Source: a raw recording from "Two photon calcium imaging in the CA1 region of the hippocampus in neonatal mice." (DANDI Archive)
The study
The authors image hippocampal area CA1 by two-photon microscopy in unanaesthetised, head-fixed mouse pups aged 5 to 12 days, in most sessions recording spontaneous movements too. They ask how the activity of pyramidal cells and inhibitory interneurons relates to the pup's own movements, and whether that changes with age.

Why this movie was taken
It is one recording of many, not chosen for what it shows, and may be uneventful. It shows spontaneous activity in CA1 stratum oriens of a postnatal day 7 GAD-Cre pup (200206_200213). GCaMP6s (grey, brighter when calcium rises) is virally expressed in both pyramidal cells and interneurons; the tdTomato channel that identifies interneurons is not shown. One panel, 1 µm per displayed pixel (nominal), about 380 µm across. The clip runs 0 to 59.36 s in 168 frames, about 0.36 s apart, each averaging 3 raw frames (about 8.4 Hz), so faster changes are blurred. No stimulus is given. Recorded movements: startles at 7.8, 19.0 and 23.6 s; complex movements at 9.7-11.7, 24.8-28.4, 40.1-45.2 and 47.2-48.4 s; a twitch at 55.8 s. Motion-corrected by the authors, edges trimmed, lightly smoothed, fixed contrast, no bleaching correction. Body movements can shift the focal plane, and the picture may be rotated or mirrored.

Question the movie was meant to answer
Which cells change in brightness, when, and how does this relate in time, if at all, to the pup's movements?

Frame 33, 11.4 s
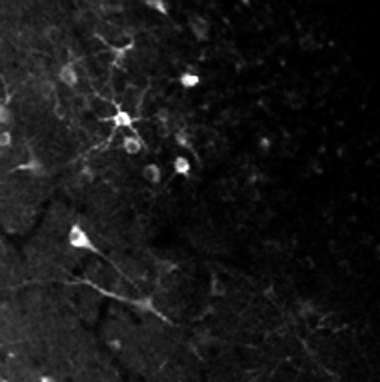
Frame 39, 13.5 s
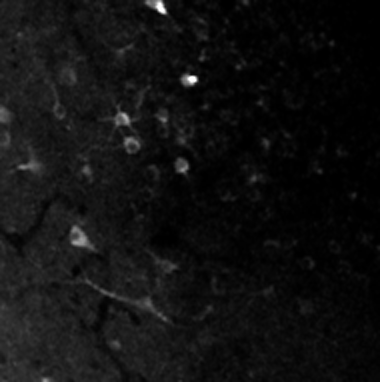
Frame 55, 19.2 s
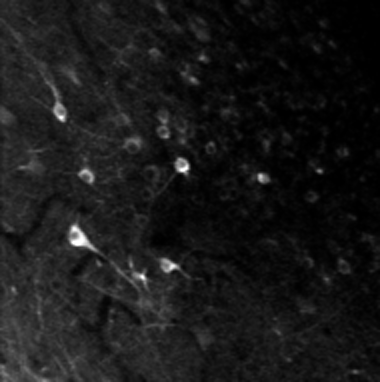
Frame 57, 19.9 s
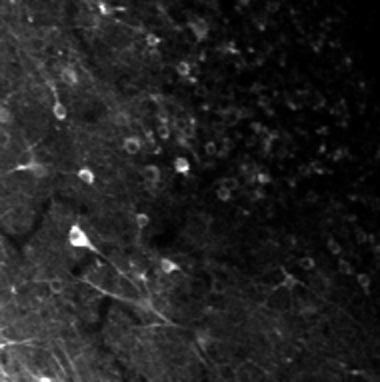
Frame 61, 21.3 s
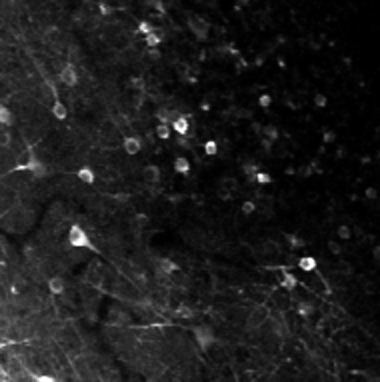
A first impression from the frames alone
One probable interneuron lights up with every complex movement but not visibly in the other bursts. Seen: this cell and its dendrites brighten in all four scored complex movements (about 10.0-11.7, 25.9-28, 41.6-44 and 48.0-48.3 s). It stays dim or invisible in the bursts near the 19.0 s startle, at 32.3-33.8 s, at 52.6-54 s and around the 55.8 s twitch. The 33.1-33.8 s burst is the best control, because the cell's dim outline is in place while neuropil, the tapering cell and the compact soma are bright. Inference: it may receive input tied to sustained, multi-limb movement rather than to network bursts in general. Caveats: the plane shifts during movements, often toward this cell's dendrites; there are only four movements; and the cell also brightened at 0.4-1.1 s, when no movement is recorded, although one could have ended before the clip began.

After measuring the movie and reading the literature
One hippocampal cell favours a pup's long movements
In a one-minute recording from a week-old mouse pup, one star-shaped hippocampal cell brightened in four of four long movements and not clearly in five of five other network bursts while still in view, but one of its five brightenings came with no movement scored, so a true link to long movements is not proven.

The decisive tests, tdTomato as a focus and identity control and the full session, cannot be run here, and some of the selectivity statistics go against the claim. What follows concerns one cell in one minute.

In this P7 pup a star-shaped neuron in stratum oriens, upper member of an adjacent pair, brightens with its dendrites in four of four scored complex movements. Three responses are large, about 3460-4080 units from 280-440; the fourth is weak, ending at 1332. Brightness decays with a time constant of 1.6-2.1 s, as calcium does, and the clear rise follows movement onset by 0.25-1.5 s.

In five of five other bursts, around the 7.8 and 19.0 s startles, at 32-34 s, at 52-54 s and around the 55.8 s twitch, it shows no clear response although neighbours and neuropil do; nor does it after the 23.6 s startle. The fear was that movement had taken it out of focus. But its resting soma outline lies in the same place in each, with 76-101% of resting contrast (188% at 33-34 s, on an earlier tail), and the activity template stays at 0.12-0.40 against 0.66-1.43 in movements. A full transient could not be hidden; a small one at 33.1 s could.

So it does not simply follow network bursts in this minute. A tie to sustained movement is less sure. One of its five episodes, at 0.4-0.7 s, has no scored movement, though the clip's start hides what came before. Across the field it is the only one of 98-135 ROIs with at least four episodes to have 80% in complex movements, with a field-wide P of 0.04-0.065, but at a stricter threshold the weak event drops out and no ROI qualifies. The true labelling ranks first of 126 for mean contrast but 7-8 for worst-case contrast, and second and 24th of 210 once the unscored rise is counted. Ensemble membership, or a wake-like state, would explain the data as well as movement input. No other movie can test this cell.

The source paper reports movement activation of both pyramidal cells and interneurons before P9, and no difference between twitches and complex movements at population level, after which they were pooled. Adult oriens interneurons with locomotion-linked soma and dendrite calcium are known (PMC6428725). What is left is a possible early single-cell example: well confirmed as an observation, weakly established as selectivity, with mechanism and cell type untested.

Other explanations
1. Focus artefact (cell leaves the plane in the other bursts). For: a plane-like similarity index covaries with its activity, lowest near 16-24 s and 53-55 s. Against: soma outline keeps 76-101% of resting contrast there, dendrites light, decays of 1.6-2.1 s outlast shifts. About 3% for the main effect; single frames near 26.3 and 42-43 s may be distorted.
2. Chance pattern picked from about 200 ROIs. For: the field-wide P is only 0.04-0.065 and vanishes at a stricter threshold; other arbitrary splits have cells with cleaner worst-case separation, e.g. ROI (183, 168). Against: mean contrast ranks 1 of 126. About 35%.
3. Slow state (wake versus active sleep) or ensemble membership rather than movement. For: the authors assign complex movements to wake; windows of movements 3 and 4 share population patterns (r 0.62), and the 7.8 and 19 s startle bursts share another (r 0.47). Against: other complex windows correlate weakly (0.12-0.32); no state recording. About 40%, overlapping with the main explanation.
4. Response graded by movement duration or strength. No response after 3 of 3 startles and 1 of 1 twitch, but movement amplitude is not available. Not excluded.
5. Pyramidal cell rather than interneuron: tdTomato not shown; about 15%.

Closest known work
Nearest opened: PMC9363116 (passages). Same dataset; P5-8 CA1 interneurons activated by movement. Differs: population average, movement types pooled after finding no difference. Left as new: one cell's apparent difference between complex movements and other bursts.
PMC6428725 (passages opened): adult CA1 oriens/alveus interneurons in awake mice show spreading regenerative dendritic calcium in locomotion, and spreading plus local signals in immobility. Same: soma and dendrites light with sustained movement. Differs: adult, treadmill, no test against startles or network bursts.
Seen only as abstract openings: PMC10808551 (adult PV interneurons follow running speed, CA1-3 SOM similar), PMC5363363 (behaviour-dependent firing of adult somatostatin-positive cells), PMC10217913 (somatosensory-evoked early sharp waves in neonatal rats), PMC4995095 (gating of reafference in wake but not sleep movements in a neonatal sensory nucleus).

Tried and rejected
Focus loss as the cause of non-responses: rejected by resting-outline gain with random-site control. Whole-field plane index: partly covaries with the cell, confounded by activity. Hidden movement at 0.4-1.1 s: population vector correlates 0.25, 0.11, 0.13, 0.21 with complex windows and 0.26 with the 7.8 s startle window, so undecided. Circular-shift test on summed rises: this cell p near 0, 29 of 198 ROIs below 0.05 against about 10 expected; does not treat episodes as the unit. A first episode test used the frame before each rise and so put the 9.95 s rise outside its movement, giving no qualifying ROI; redone with the frame after, result above. Equal 3.0 s windows gave ranks 5 and 118, but the window from 7.0 s then reaches the 9.95 s rise, so it is not a valid control. Projection, averaging or excerpting: no projection; averaging three raw frames (0.36 s) cannot make rises lasting seconds, though it can blur focus shifts and onset times; the excerpt matters most, as 504 of 12,500 raw frames were seen and any movement before 0 s is cut off.

